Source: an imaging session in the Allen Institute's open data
# Visual cortex holds a still image while the cells carrying it change

Neurons in the visual cortex are usually described as responding to change and falling quiet when nothing happens. In this mouse, which looked at motionless stripes for up to a minute at a time, the cortex as a whole did not fall quiet. It signalled the stripes as strongly after 25 seconds as after one. What changed was the set of cells carrying the signal. A first burst reported the difference between the new image and the old one. Over the next five seconds many early responders faded, while other cells, often deeper ones, built up.

Meanwhile, every few seconds, a surge unrelated to any change on the screen lifted most of the population, often just before a lick. The mouse had barely learned its task, and its licks were tied more closely to these surges than to the stripes.

## The circuit and the experiment

The primary visual cortex receives the eye's signals through the thalamus, mainly in layer 4. Layers 2 and 3, above it, recombine those signals and send them to other cortical areas. Layer 1, at the surface, holds a thin scattering of inhibitory cells among fibres arriving from elsewhere in the brain.

The animal was a 16-week-old male whose neurons, excitatory and inhibitory alike, made the fast calcium indicator jGCaMP8s, confined to the cell body. A two-photon microscope followed 1,681 cells for an hour, about 9.5 times a second, in a column 400 µm wide. Its eight planes ran from 41 µm deep, in layer 1, to 312 µm, probably near the top of layer 4. Activity is given as ΔF/F, the percentage rise in a cell's fluorescence over its baseline.

The mouse was at an early stage of learning to detect changes. A striped pattern, or grating, stayed on the screen until it switched between vertical and horizontal with no gap. A lick within a second of the switch earned water, and an early lick postponed the switch. There were 263 changes, 16 of them with free water, and gratings lasted a median of 9 seconds and at most 67.

There were four gratings: vertical at 0° and 180°, and horizontal at 90° and 270°. I call the members of each pair twins. Twins share an orientation and presumably have their light and dark bars exchanged. A cell that tells them apart therefore cares where the bars lie.

## 1. A motionless grating stays fully represented

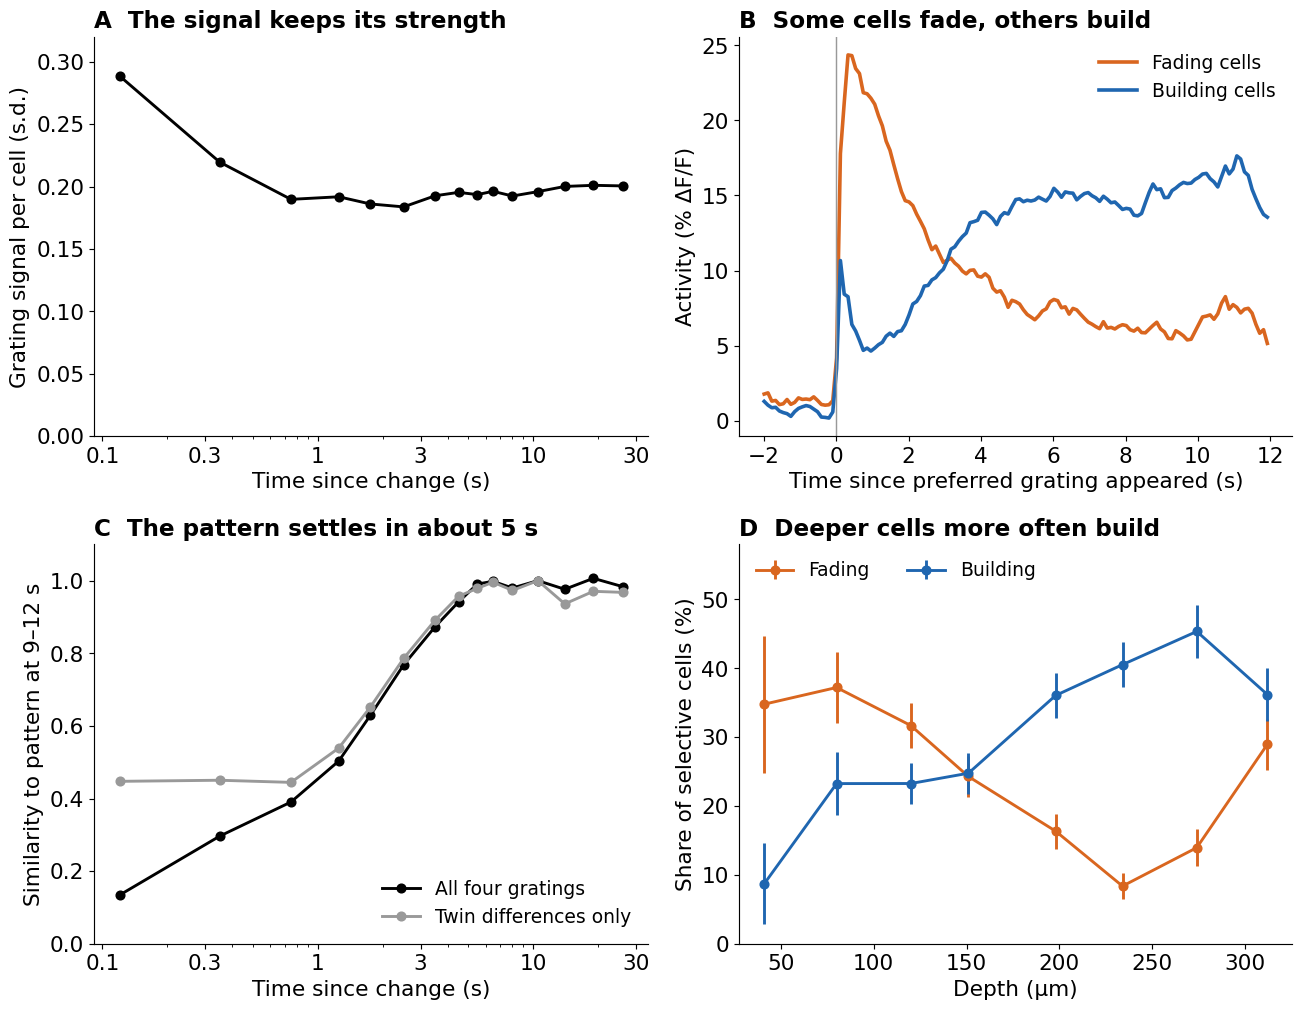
Four to seven seconds after a change, 84% of cells still distinguished among the four gratings, against essentially none when the grating labels were shuffled. The share rose from 62% at 80 µm to over 90% at 234 µm and below. A similar rise of responsiveness with depth is known from other work (O'Herron and colleagues, eNeuro, 2020), although here the deep cells also pick up more light from their neighbours.

Pooled over cells, the difference that the gratings made was 0.19 of a cell's standard deviation at one second and 0.20 at 22–30 seconds (panel A). A single snapshot of the population identified the grating 98% of the time on new presentations. It did about equally well in the 20 presentations that lasted beyond 30 seconds.

The lasting signal held more than orientation. Two-thirds of all cells distinguished at least one pair of twins, and twin differences made up 53% of the variation in activity due to the gratings. The twins were also unequal. At the two deepest levels, the 90° grating drove about twice the mean activity of its twin.

Such sensitivity to bar position is the mark of simple cells, which have separate zones excited by light and by dark. A column this narrow sees only a small part of the screen, so one twin may happen to place a more effective bar or edge there. Small eye movements could help to keep the response alive. They cannot often have shifted the image by a whole bar, or the twins would have been confused.

## 2. Fading cells give way to building cells

The steady total hid two opposite trends (panel B). Of 1,280 clearly selective cells, 22% faded during their preferred grating, 33% built up and the rest showed no clear trend. On trials not used to sort them, fading cells fell from 19% ΔF/F at 0.5–2 seconds to 7% at 5–7 seconds. Building cells rose from 5% to 15%, and 98% of the cells in both groups kept their direction. The time constants were 1.7 seconds for fading and two to three for building, and the curves crossed at three seconds.

The population pattern changed accordingly (panel C). On a scale where 1 means identical apart from noise, the pattern at 0.5–1 second had a similarity of only about 0.4 to the pattern at ten seconds. By five to six seconds the similarity was 0.99, and the pattern then stayed put.

The build-up is too slow to be calcium simply accumulating, because the same cells lost half their signal within 0.4 seconds when their grating left. Both trends were also present in the 56 presentations with no licking and little movement.

Depth mattered (panel D). At 80–151 µm, 30% of selective cells faded and 24% built. At 234–312 µm, 16% faded and 41% built. This is no general rule of layers, however. Fading became common again in the deepest plane, and the gradient came mostly from cells preferring the 90° grating. Cells preferring vertical gratings tended to build in both depth ranges.

Heintz and colleagues (Nature Communications, 2022) found a similar, roughly balanced split in layer 2/3 during ten seconds of drifting gratings. They traced the weakening to parvalbumin interneurons and the strengthening to a subset of somatostatin interneurons. Shifting inhibition may act here too, with no motion on the screen, though cell types were not identified.

Part of the fading, however, was an after-effect of the previous image. Fading cells lost 15% ΔF/F after one of the two possible preceding gratings and only 6% after the other. Building cells gained about the same after either, 10% and 8%.

## 3. The first burst reports the new image minus the old

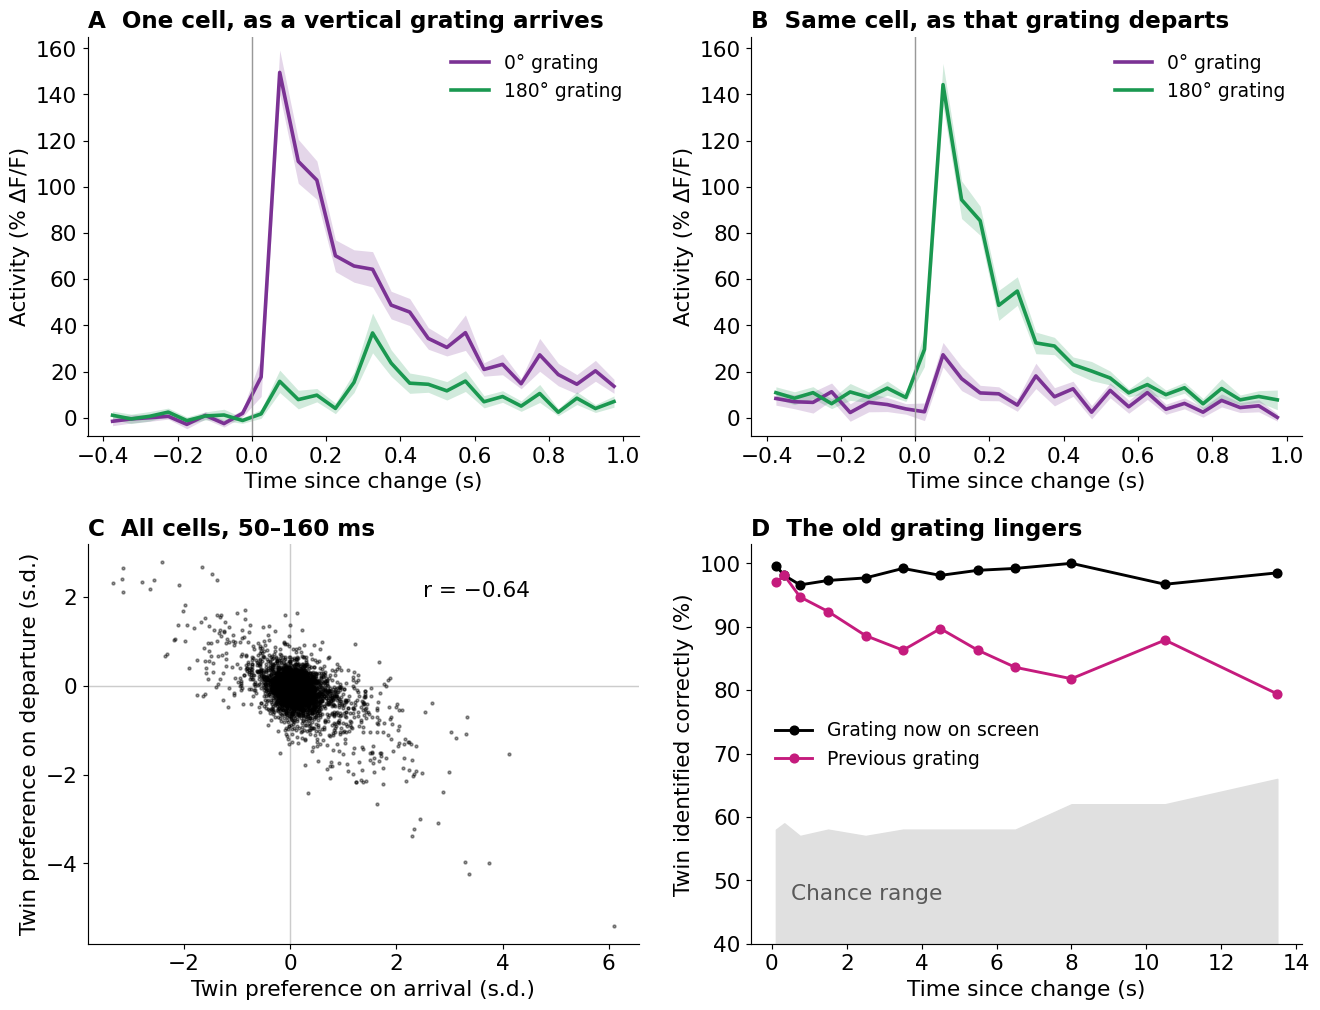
Each change set off a burst that began at about 45 ms and peaked near 100 ms, followed by a smaller peak at 330 ms. The first burst depended on the grating that had just vanished almost as much as on the one that had appeared. The old grating's effect was nearly nine-tenths the size of the new one's.

The two effects had opposite signs. The clearest example (panels A and B) responded strongly when the 0° grating arrived, and just as strongly when its twin departed. Across all cells, twin preference on arrival and on departure had a correlation of −0.64 (panel C), whereas shuffled trials stayed within about ±0.23. The reversal was purest at 198 µm, at −0.82, and was absent in layer 1. Leftover calcium cannot explain it, since that would give a positive correlation.

The burst was also more concerned with bar position than the settled response was. Twin differences made up 81% of its variation across gratings.

The probable cause is that the fast pathway from the retina signals local brightening and darkening. To such a pathway, removing a dark bar is much like adding a light one. A simple cell fed by it will respond to the new picture minus the old. The subtraction was not exact, as particular pairings of old and new had effects of their own, which a firing threshold would produce.

## 4. The old grating leaves a negative trace for over ten seconds

The previous grating did not drop out when the burst ended (panel D, which uses briefer samples). The population revealed which twin had come before on 90% of new trials at 5–7 seconds after the change. At 10–15 seconds it still did so on 81% of 68 trials, where chance reached at most about 68%. The same activity said nothing about the grating two steps back (53%) or the one still to come (52%), which argues against slow drift. The trace was equally clear in uncorrected fluorescence and remained when the mouse was not running.

This trace was also a negative. At 5–7 seconds, cells were less active if the previous grating had been their preferred twin. The deficit was about a fifth of the preference they showed while that grating was on the screen.

The effect resembles an afterimage and probably reflects slow recovery from adaptation. It could arise in the retina, the thalamus or the cortex, and nothing suggests that the mouse used it as a memory. Because every grating followed one at right angles, recovery from that orientation may also account for part of the slow rise of the building cells.

## 5. Surges lift the column before licks

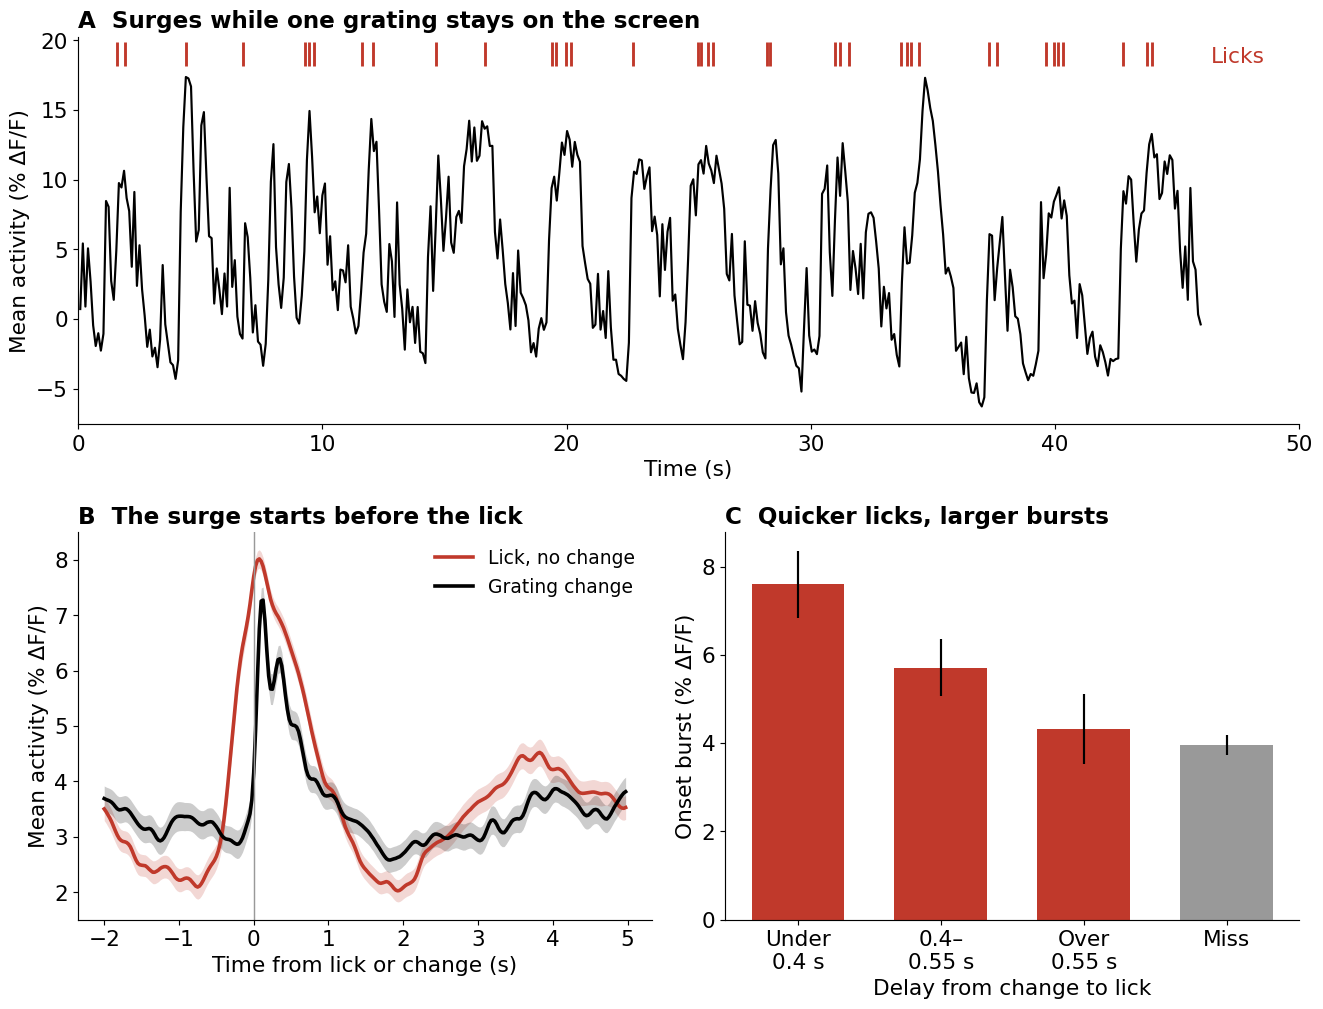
While the screen stood still and the mouse was not running, the population rose and fell together (panel A shows an unusually regular stretch). Surges lasted about 1.4 seconds and came 10 to 15 times a minute, depending on how small a surge is counted. Their median spacing was 4.0 seconds, but over the session it varied as widely as that of random fluctuations.

Around 355 licks made well away from any change, activity began to climb 0.4 seconds before the tongue reached the spout (panel B). It reached half its height about 0.18 seconds before the accompanying twitch of the running wheel did. It then fell to a trough at two seconds and rebounded near four.

These surges were at least as large as the response to the stimulus. Over a 0.7-second window, mean activity rose by 4.5% ΔF/F around a lick and by 2.5% after a change. A lick reliably raised the signal of 95% of cells, and a change 54%, or about 65% and 35% with all shared background light removed. The share of cells producing a large, distinct calcium transient doubled from 2.4% to 5.1% around a lick, matching the 5.0% after a change. This doubling argues against mere movement of the brain.

Surges also strengthened the visual signal. Selective cells' lead for their preferred grating over the others doubled, from 4% ΔF/F in the lulls to 8% at the peaks. Which cells rose around a lick depended on the screen. The pattern repeated with a correlation of 0.71 under the same grating, but only 0.29 under different ones.

Licking was not required. Only 53% of surges came with a lick, against 23% of random moments, and wheel twitches without a lick also came with surges. Between the first ten minutes and the last half hour, licking fell from 51 to 8 licks a minute, yet surges slowed only from 15 to 13 a minute.

Movement and arousal are known to drive much of the activity in mouse visual cortex. My guess is that a pulse of arousal or readiness to move, delivered by neuromodulatory or feedback fibres, amplifies the visual input. But small eye movements, which I could not measure, would shift the stripes on the retina and could also produce surges that depend on the grating.

## 6. The cortex registers changes that the mouse ignores

The mouse licked in time for 55 of 247 test changes, or 22%. It also licked for 8 of 38 sham changes, or 21%. A better-sampled estimate of chance, from comparable moments without a change, was 15–18%, so the changes probably had a small influence. The hit rate fell from 14 of 18 in the first ten minutes, when the mouse was licking constantly, to 18 of 150 in the last half hour.

The cortex had the information throughout. The burst's pattern across cells marked 100% of the changes the mouse caught and 97% of those it missed, with 0.4% false detections at other times. Its overall size alone was a poor guide.

Bursts were larger on hits, at 6.1% against 4.0% ΔF/F, and it is tempting to read this as better seeing. But the excess depended on how soon the lick came (panel C). Hits slower than 0.55 seconds had a burst of 4.3%, about the same as misses. Because a surge starts 0.4 seconds before a lick, the excess could simply be the front of that surge.

One result does favour a sensory influence. Changes to 0° or 90° evoked larger bursts than changes to their twins, 5.7% against 3.2%, and drew twice the hit rate, 30% against 15%. I noticed this grouping after the fact, so it is tentative. A strong burst may sometimes tip the animal into a lick. What this mouse lacked was probably the link from signal to action and, later in the hour, motivation.

## 7. Layer 1 is slow, and running divides the column

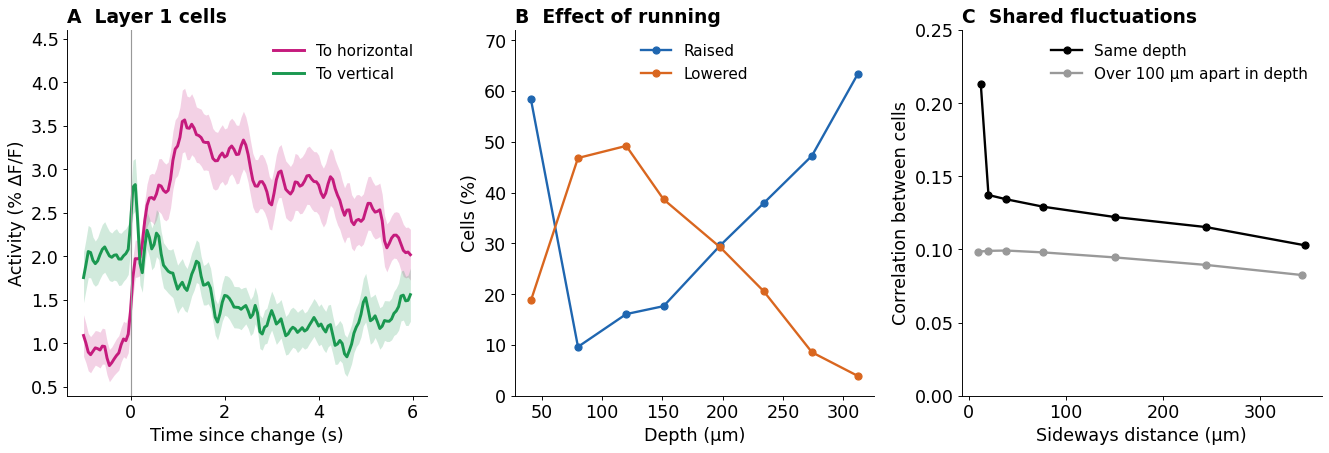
The 48 cells at 41 µm, presumably inhibitory given their position, had only a small onset burst. Their main response was a slow swell to horizontal gratings that peaked after about 1.2 seconds (panel A). Twenty-eight of them preferred horizontal and only two preferred vertical. Deeper planes leaned towards horizontal too, but below 100 µm that bias came from the 90° grating alone. Nine of the 28 told the horizontal twins apart, against two-thirds of such cells below 100 µm, so layer 1 may pool inputs and partly lose track of bar position. In auditory cortex, layer 1 interneurons are known to gather long-range input and to inhibit dendrites for long periods (Abs and colleagues, Neuron, 2018), which would suit a slow role.

Sustained running, unlike the brief surges, affected depths differently (panel B). It raised the activity of 58% of layer 1 cells. Just below, at 80–151 µm, it lowered 45% of cells and raised only 15%, though their mean barely moved. At 234–312 µm the balance reversed, with 48% raised and 12% lowered. Deep cells gained more than upper cells in 12 of the 13 longer running bouts.

One possibility is that running excites the whole column while also recruiting layer 1 inhibition, which falls hardest on the nearest cells. The evidence is limited to little more than two minutes of running, and the background glow showed the same gradient, so blood flow or tissue movement may contribute. Large transients confirmed the increases in layer 1 and in the deep planes. In the upper planes they changed by between −21% and +19%, so the suppression there is the less certain half of the result.

## 8. Activity is sparse, and preferences are intermingled

The median cell produced two large transients a minute, each about 65% ΔF/F high and 0.4 seconds wide. This is a lower bound on its firing, since dimmer cells showed fewer. The most selective tenth of the cells carried about half of the settled grating signal.

Cells 15–50 µm apart shared a preferred grating 34% of the time, and cells over 200 µm apart did so 33% of the time. Their fluctuations also depended little on distance (panel C). Correlations fell from 0.13 at 25–50 µm to 0.10 beyond 300 µm, or from 0.05 to 0.03 with all background light removed. Only touching cells stood out, probably because their light mixes. The picture is of visual preferences mixed cell by cell, as is usual in mice, on top of a column-wide rise and fall.

The recording included about 20 seconds without a grating at each end. Mean fluorescence then was within 1% of its level during the neighbouring gratings. Selective cells averaged 4% ΔF/F with no grating, 9% during their preferred one and 2–3% during the others. A still grating therefore seems to redistribute activity without adding any, as expected if inhibition tracks excitation.

Shared fluctuations were weaker without a grating. Mean correlations were 0.03 and 0.04 in the two periods, against a median of 0.13 in equally long stretches with one, even though the mouse licked during the first period. The surges may need an image to act on, but two short samples cannot settle that.

## What this session adds

All of these measurements come from one column in one mouse, and the mechanisms are inferences. Within that limit, the same population carried three signals: a fast report of what had just changed, a slowly assembled report of what was still there, and surges that strengthened that report and often accompanied the animal's own actions. The fast report was nearly flawless while the behaviour was close to chance. Later training would show whether the licks come to follow it.

